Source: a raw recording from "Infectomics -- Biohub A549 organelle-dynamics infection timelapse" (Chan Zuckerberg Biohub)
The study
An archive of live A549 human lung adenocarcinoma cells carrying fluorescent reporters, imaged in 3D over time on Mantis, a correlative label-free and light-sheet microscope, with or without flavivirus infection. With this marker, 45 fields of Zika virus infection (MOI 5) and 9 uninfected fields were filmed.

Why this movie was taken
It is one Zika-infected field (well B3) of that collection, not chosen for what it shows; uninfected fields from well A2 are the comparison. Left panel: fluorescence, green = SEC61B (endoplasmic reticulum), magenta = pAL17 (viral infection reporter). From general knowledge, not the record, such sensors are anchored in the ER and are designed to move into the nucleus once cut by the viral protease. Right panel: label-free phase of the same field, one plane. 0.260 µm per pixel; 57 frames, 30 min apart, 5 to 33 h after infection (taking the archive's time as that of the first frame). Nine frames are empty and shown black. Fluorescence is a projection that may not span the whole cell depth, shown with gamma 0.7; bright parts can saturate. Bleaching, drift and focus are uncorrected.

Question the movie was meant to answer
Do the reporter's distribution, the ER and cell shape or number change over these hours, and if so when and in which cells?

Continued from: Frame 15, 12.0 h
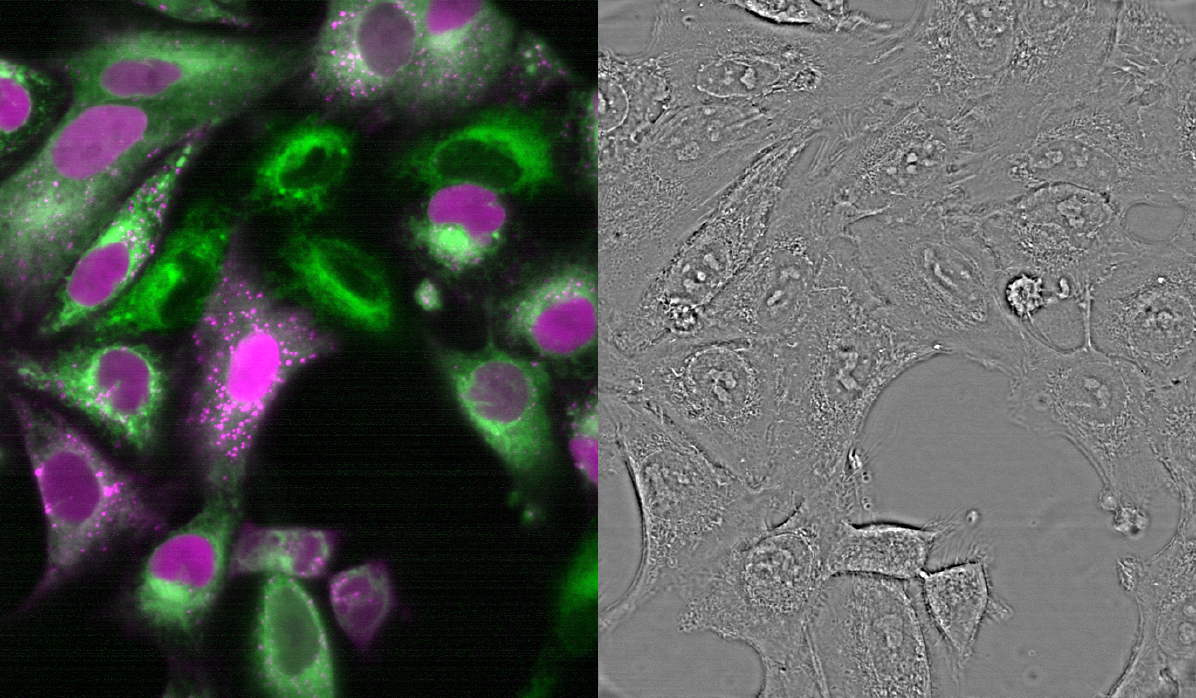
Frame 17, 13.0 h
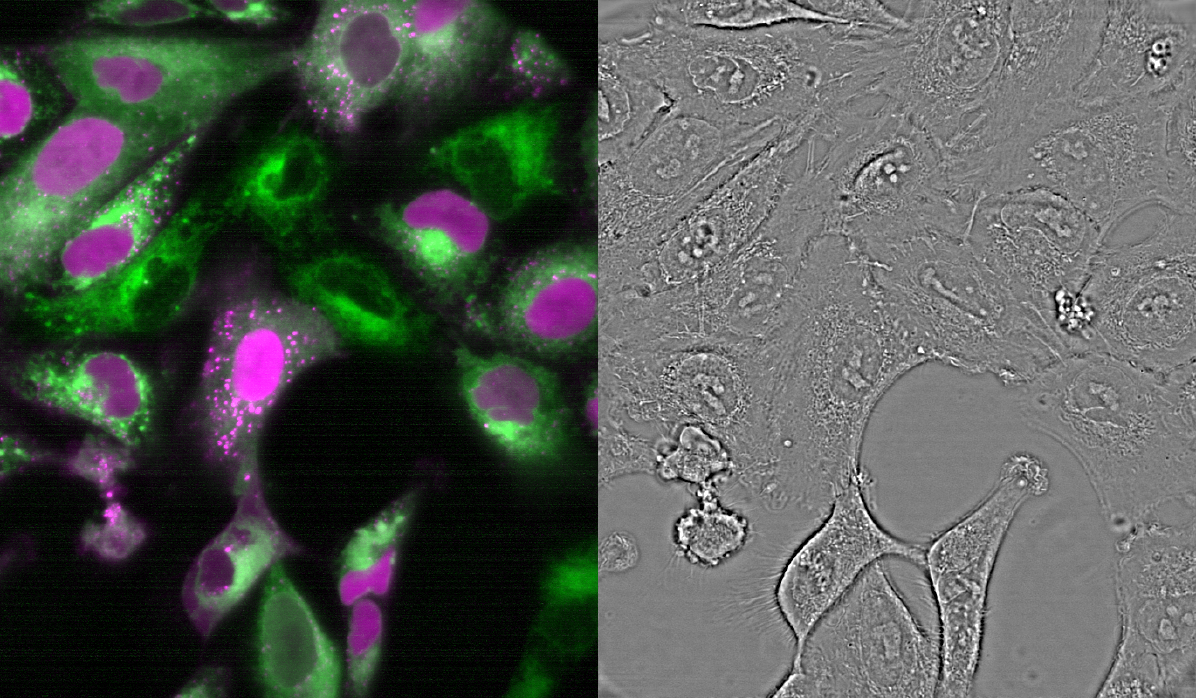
Cell division is spreading among the lower cells. The pAL17-positive cell at lower left, still flat at 12 h, contracts by 12.5 h into a steep-edged teardrop with retraction fibres; its reporter fills the cytoplasm around a dark centre, probably condensed chromosomes. By 13 h two blebbing bodies remain joined by a thin strand lined with pAL17 puncta, most likely late cytokinesis, though fragmentation in death is possible until the daughters respread.

The earlier daughters support that reading of such shapes: by 12.5 h both have refilled their nuclei with pAL17, then they lengthen, with ER massed beside the nuclei. This rapid recovery fits reimport after the nuclear envelope reforms and needs no new cleavage. The surviving paired cell now probably enters mitosis, rounding up with fibres as pAL17 leaves its shrunken nuclear area for the cytoplasm.

The loaded cell's nucleus stays bright. The detached fragment breaks into granules and loses nearly all SEC61B, as expected of a disintegrating fragment.

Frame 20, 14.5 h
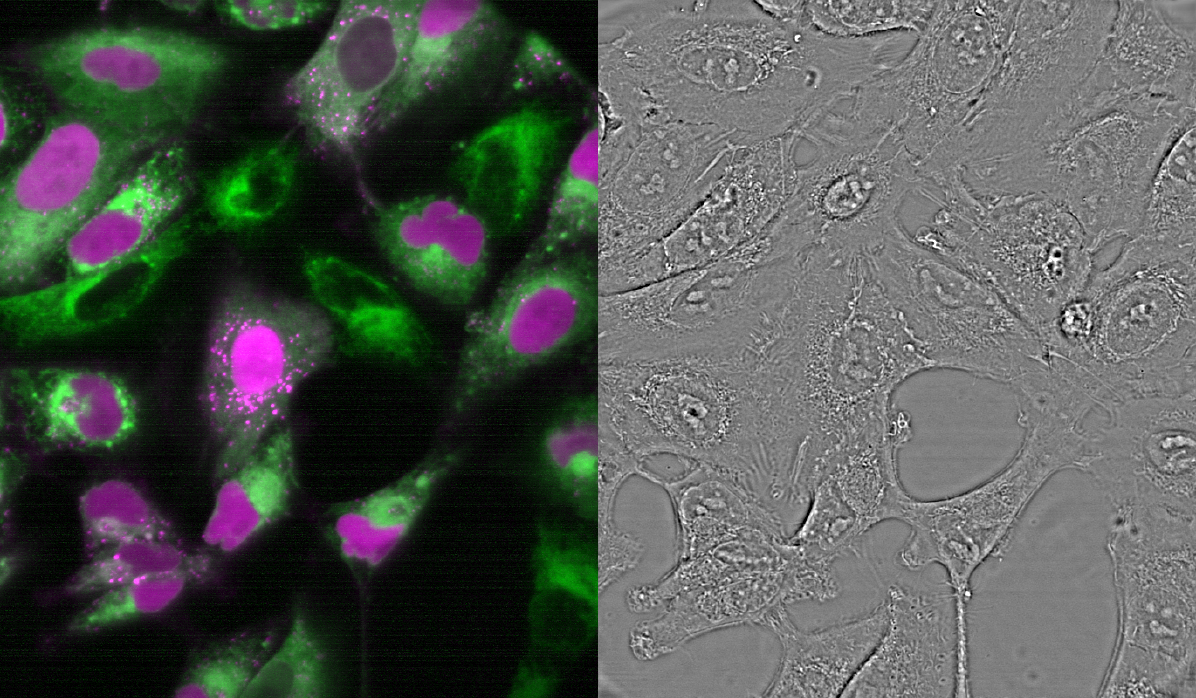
Both late divisions are completed, so these lower cells still progress through mitosis. The blebbing bodies at 13 h were in cytokinesis, not fragmenting in death: the upper one respreads with a pAL17-filled nucleus by 13.5 h, and the lower, still compact and dark-centred then, catches up by 14 h. The surviving paired cell has split into two by 13.5 h, each with a small, dim nuclear area. By 14 h pAL17 fills both nuclei, while SEC61B masses on their far sides, away from the division plane, probably around the centrosomes. Refilling within about 30 min fits reimport of soluble reporter inherited from the mother, so it is not evidence of new cleavage.

Across the field, undivided cells have converted too: a typical reporter-filled nucleus is now about twice as bright as at 5 h, whereas nuclei in uninfected well A2 fade over the same hours. Cleavage is therefore widespread by 14.5 h. ER remodelling may have begun as well: in the former streak-bearing cell, SEC61B has gathered since 13 h into a dense mass that indents the nucleus.

The earlier daughters migrate apart, leaving a long thread, either a retraction fibre or an unsevered bridge. The notched pAL17-positive nucleus at upper right becomes lobed. The loaded cell keeps its bright nucleus, while its puncta draw closer to it.

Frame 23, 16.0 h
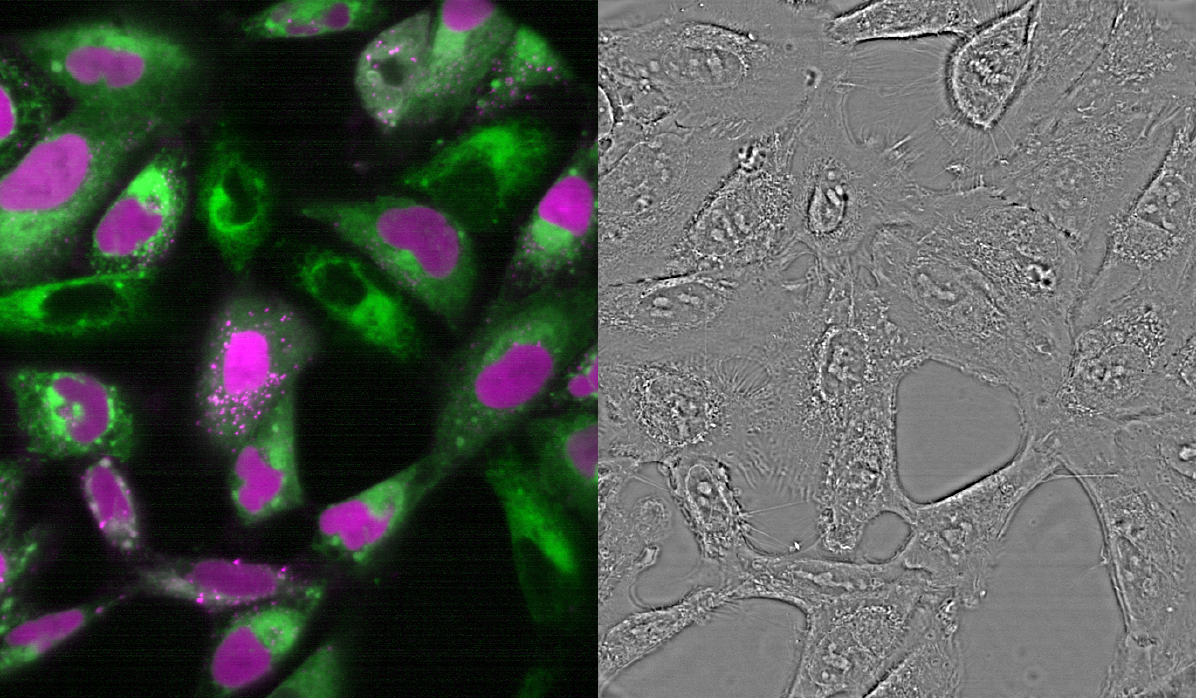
The pale-nucleus cell at the top probably enters mitosis. It is still broad and flat at 15.5 h, but by 16 h it has contracted into a steep-edged teardrop with retraction fibres, and its large nuclear area has shrunk to a small, dark region, as in the earlier dividers. Stress-induced contraction remains possible until it divides. Its nucleus never gained pAL17 beforehand, staying dimmer than its cytoplasm.

The punctate daughters separate, one lengthening and the other shrinking to a compact oval with blebs or swellings at its rim. The long thread on the daughter near the open gap is gone by 15.5 h, and the cell extends the other way.

The lobed nucleus at upper right smooths into an oval as its cell spreads, so that deformation was reversible. Left of the loaded cell, a kidney-shaped nucleus keeps cupping dense SEC61B while its peripheral mesh turns more globular. In other work Zika gathers ER clusters into dense perinuclear replication compartments (PMC10754076), which would fit. Uninfected cells also have kidney-shaped nuclei, however, so the shape alone is not proof.

The loaded nucleus stays bright.

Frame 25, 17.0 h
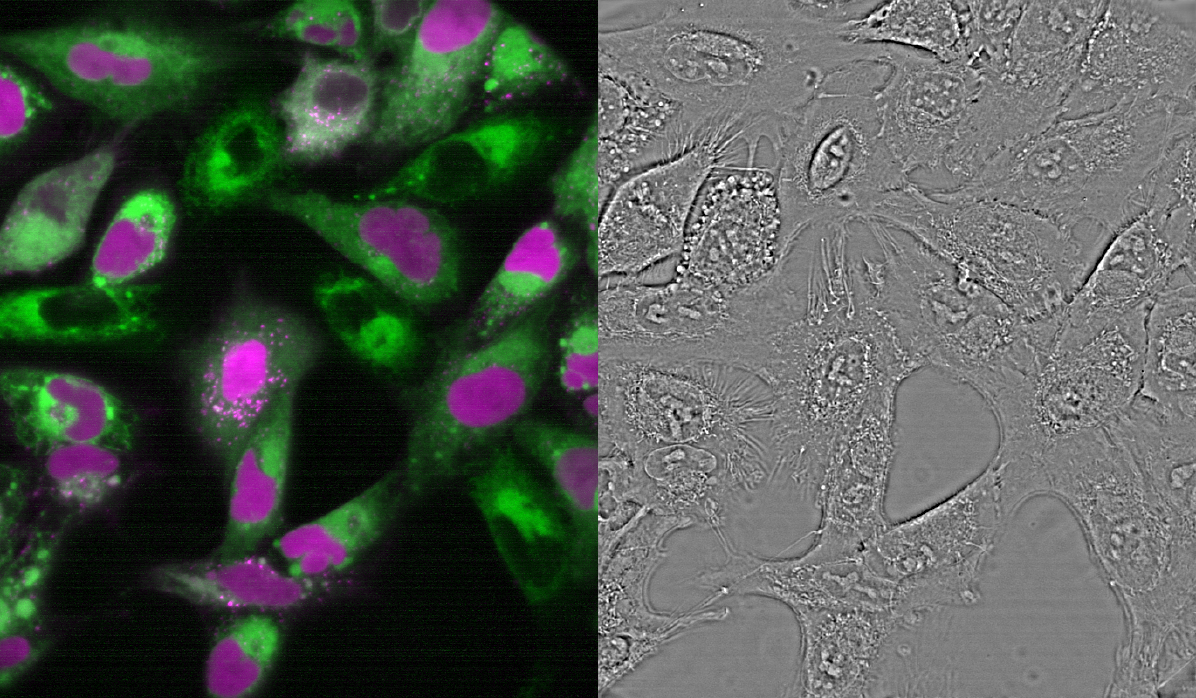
The pale-nucleus cell at the top did divide, which confirms the mitosis I inferred. By 16.5 h two small dark-nucleused cells lie where it had rounded, and by 17 h the lower one has flattened in phase. Its nuclear area nevertheless stays dimmer in pAL17 than its cytoplasm, whereas the lower daughters refilled theirs as they spread. Uncleaved, ER-held reporter would explain that difference, though reimport may just be incomplete.

The broad cell at far left probably follows into mitosis. Its large nucleus pales by 16.5 h, then the cell contracts into a teardrop with retraction fibres as pAL17 fills the cytoplasm around a small dark region.

Its neighbour contracts differently: it becomes steep-edged and its rim beads with blebs or vesicles, yet pAL17 stays nuclear beside dense ER. That argues against nuclear envelope breakdown and could be early injury or a reversible contraction.

The compact punctate daughter rounds and settles against the kidney-nucleus cell, whose ER-cupping shape persists. The loaded cell is unchanged.

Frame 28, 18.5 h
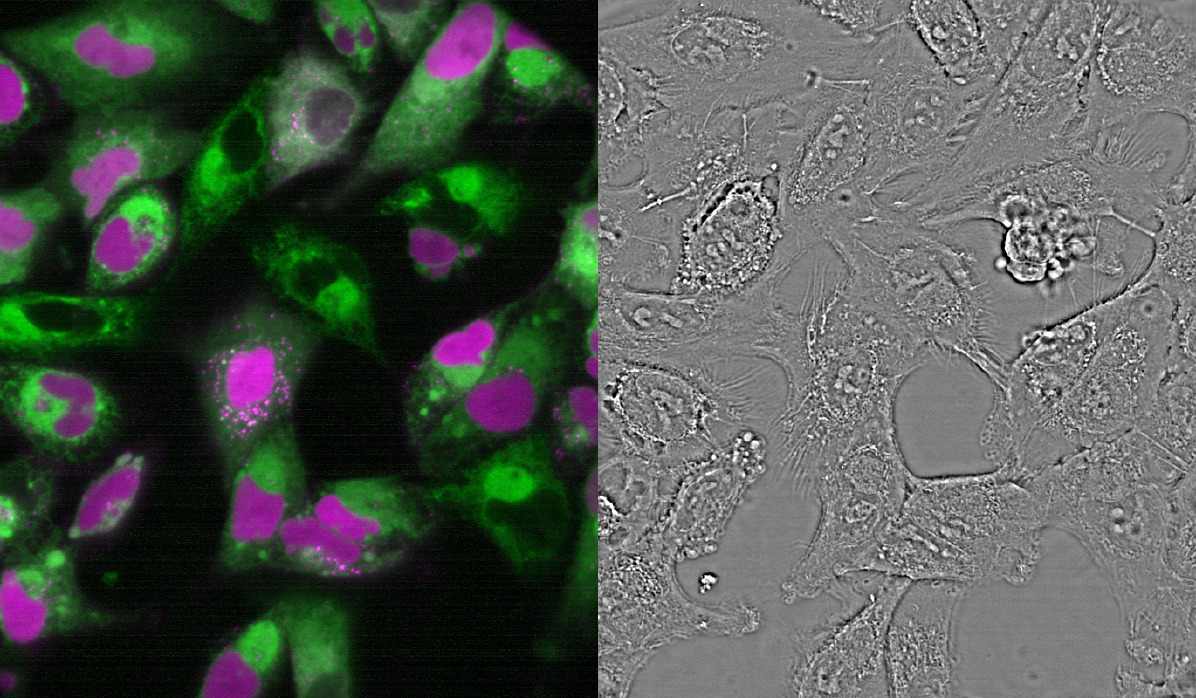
The first convincing cell death occurs between 18 and 18.5 h: the large-nucleused cell above and to the right of the loaded cell collapses into a cluster of blebs, with pAL17 confined to a shrunken body and only a thin rim of SEC61B visible in the imaged depth. At 18 h it was still spread, with diffuse ER and no mitotic loss of nuclear reporter, so this is probably apoptosis. Infection could have triggered it: this is the cell whose notched, then lobed nucleus had been rich in pAL17 for hours, although no further surge preceded the collapse.

The far-left cell did divide: two daughters appear by 17.5 h and refill their nuclei with pAL17 by 18 h. The pale-nucleus daughter at the top remains dim about two hours after division, so incomplete reimport is less likely and uncleaved, ER-held reporter more likely.

Blebbing alone does not predict death, since the compact punctate daughter blebs, then lengthens. The beaded neighbour stays contracted. The bright-nucleus cell on the right shortens against its neighbour while its SEC61B globules enlarge, perhaps through ER remodelling. The loaded nucleus is unchanged.

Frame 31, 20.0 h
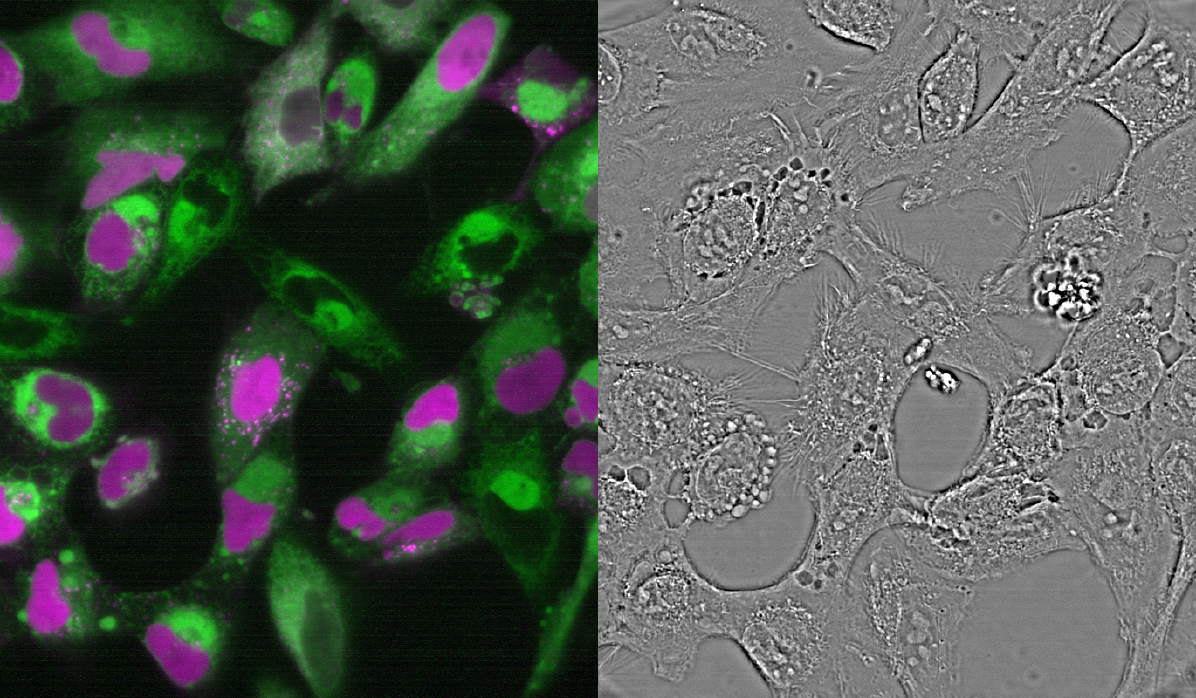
The dying cell completes an apoptosis-like breakup. By 19 h its collapsed body has divided into many round fragments, some holding pAL17 and others SEC61B. The cluster then shrinks and loses much of its pAL17 signal against a SEC61B-rich cell, while smaller fragments lie in the open gap. Caspase-driven fragmentation would explain this sequence; engulfment by the neighbour is possible but not shown.

Several survivors develop rounded, vacuole-like bodies in phase, first around the right-hand cells by 19.5 h, then where the beaded cell meets its SEC61B-rich neighbour by 20 h. In other work Zika drives ER-derived vacuolation, but these bodies cluster at cell edges and could be blebs or fluid-filled gaps. The beaded cell keeps its nuclear pAL17.

At upper right, a cell with a rounded SEC61B mass probably enters mitosis: its nucleus is filled with pAL17 at 19.5 h, but by 20 h the cell is angular, pAL17 has spread into its cytoplasm, and chromosome-like clumps show in phase. The bright-nucleus cell on the right keeps contracting, but its large SEC61B globules become sparse, weakening progressive ER remodelling. The loaded nucleus stays bright and the pale daughter's stays dim.

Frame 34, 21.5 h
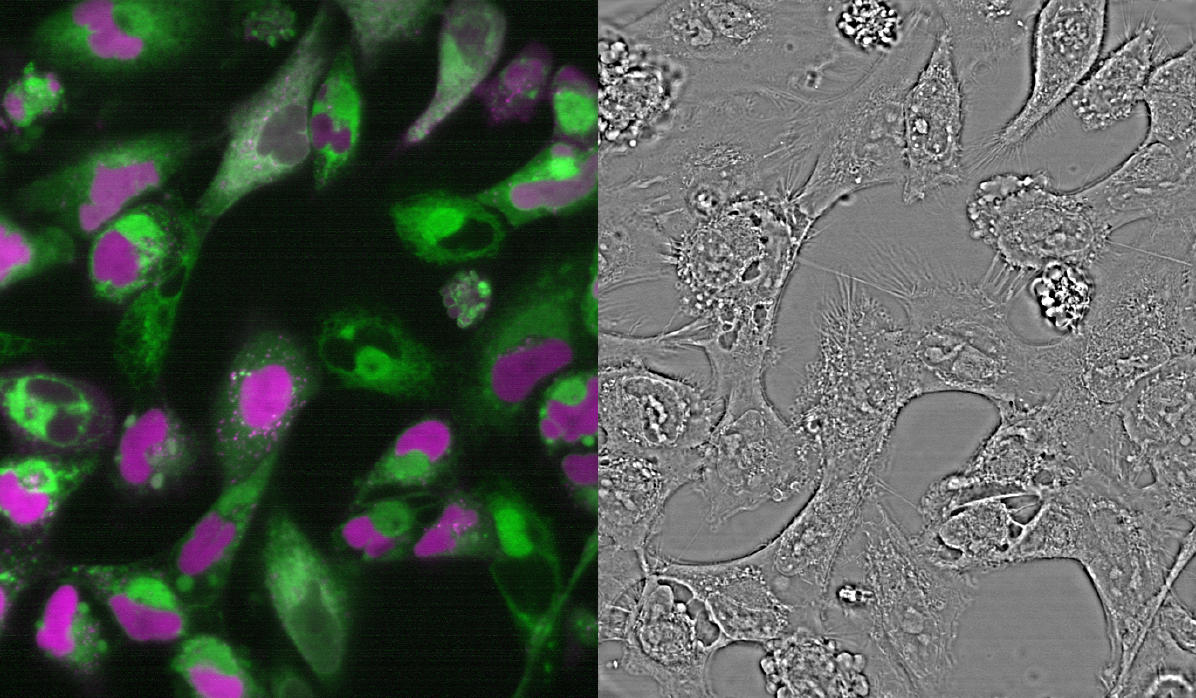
Cell death is now spreading: two more cells break up in the apoptosis-like way seen earlier. A small cell at the top has become a bleb cluster by 20.5 h, and one at the far upper left follows between 21 and 21.5 h. A third, at the bottom, blebs heavily but keeps an intact pAL17-filled nucleus, so its fate is open. The first corpse stays behind as its SEC61B-rich neighbour moves off, arguing against engulfment.

Other cells probably enter mitosis. The large bright-nucleus cell at upper right contracts with retraction fibres between 21 and 21.5 h as pAL17 evens out between nucleus and cytoplasm. The angular cell beside it rounds up at 21 h around chromosome-like clumps, then blebs with its pAL17 still dispersed. At far left, the kidney-nucleus cell loses nuclear pAL17 to its periphery inside a persistent SEC61B ring, with similar clumps in phase.

The beaded cell flattens again with its nuclear pAL17 intact, so its contraction was reversible. In the SEC61B-rich mesh cell against it, ER outlines dark voids at 21 h, making true vacuoles likely there; similar voids occur in some uninfected SEC61B-rich cells, so they are not specific to infection. The loaded nucleus stays bright while its puncta fade.

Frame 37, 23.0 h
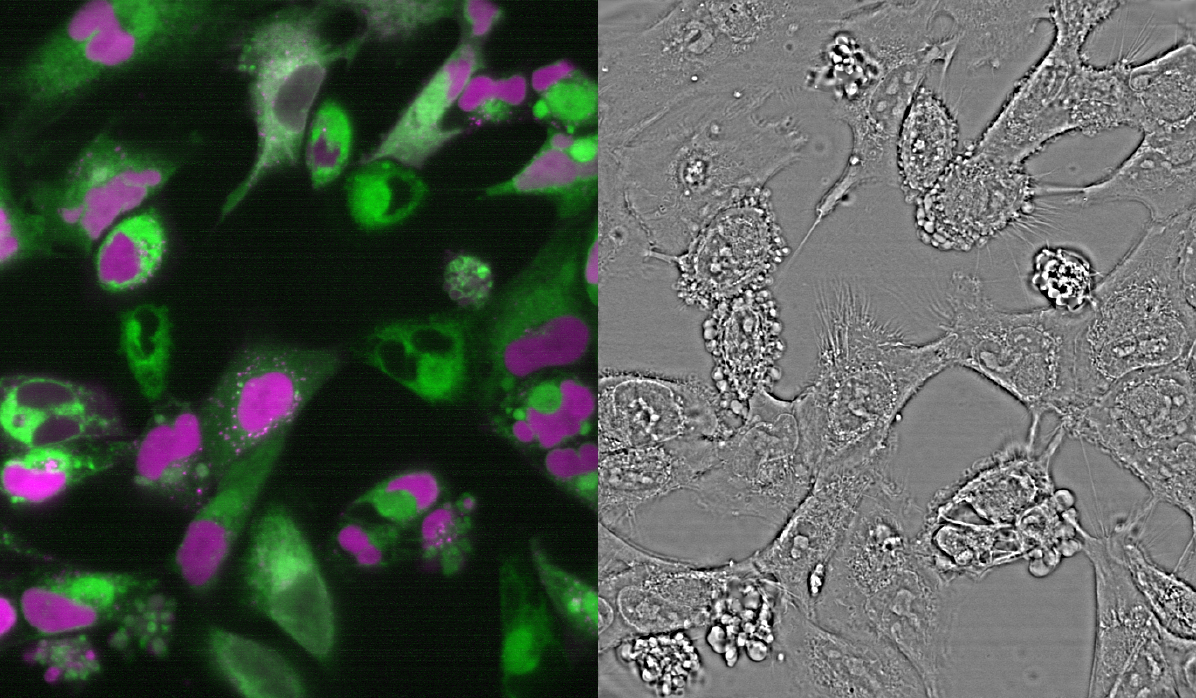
Apoptosis-like death continues to spread, now among pAL17-positive lower cells. At lower left, one cell is a cluster of fragments by 22.5 h. Beside it another cell, probably the heavy blebber, loses its nuclear contrast as pAL17 pales through the body, then breaks up by 23 h, so the nuclear barrier probably failed before fragmentation. A punctate cell in the lower central cluster starts blebbing at 22.5 h and bears grape-like blebs by 23 h. The far-upper-left corpse is gone by 22 h, probably detached.

The large cell at upper right nevertheless divides: still rounded at 22 h, it is pinched into two bodies joined by a narrow neck at 22.5 h, and both daughters have pAL17-filled nuclei by 23 h. The other two mitosis-like cells look doubtful. The angular cell regains one bright nucleus by 22 h, dumbbell-shaped by 23 h, with no sister I can identify, so it may have slipped out of mitosis. The kidney-nucleus cell at far left has not divided, and SEC61B now partitions its dark interior, suggesting nuclear folds or vacuoles.

The SEC61B-rich mesh cell below the beaded cell contracts with a beaded rim, which has proved reversible elsewhere. The loaded nucleus stays bright, and its puncta persist rather than fade. The pale daughter's nucleus stays dim.

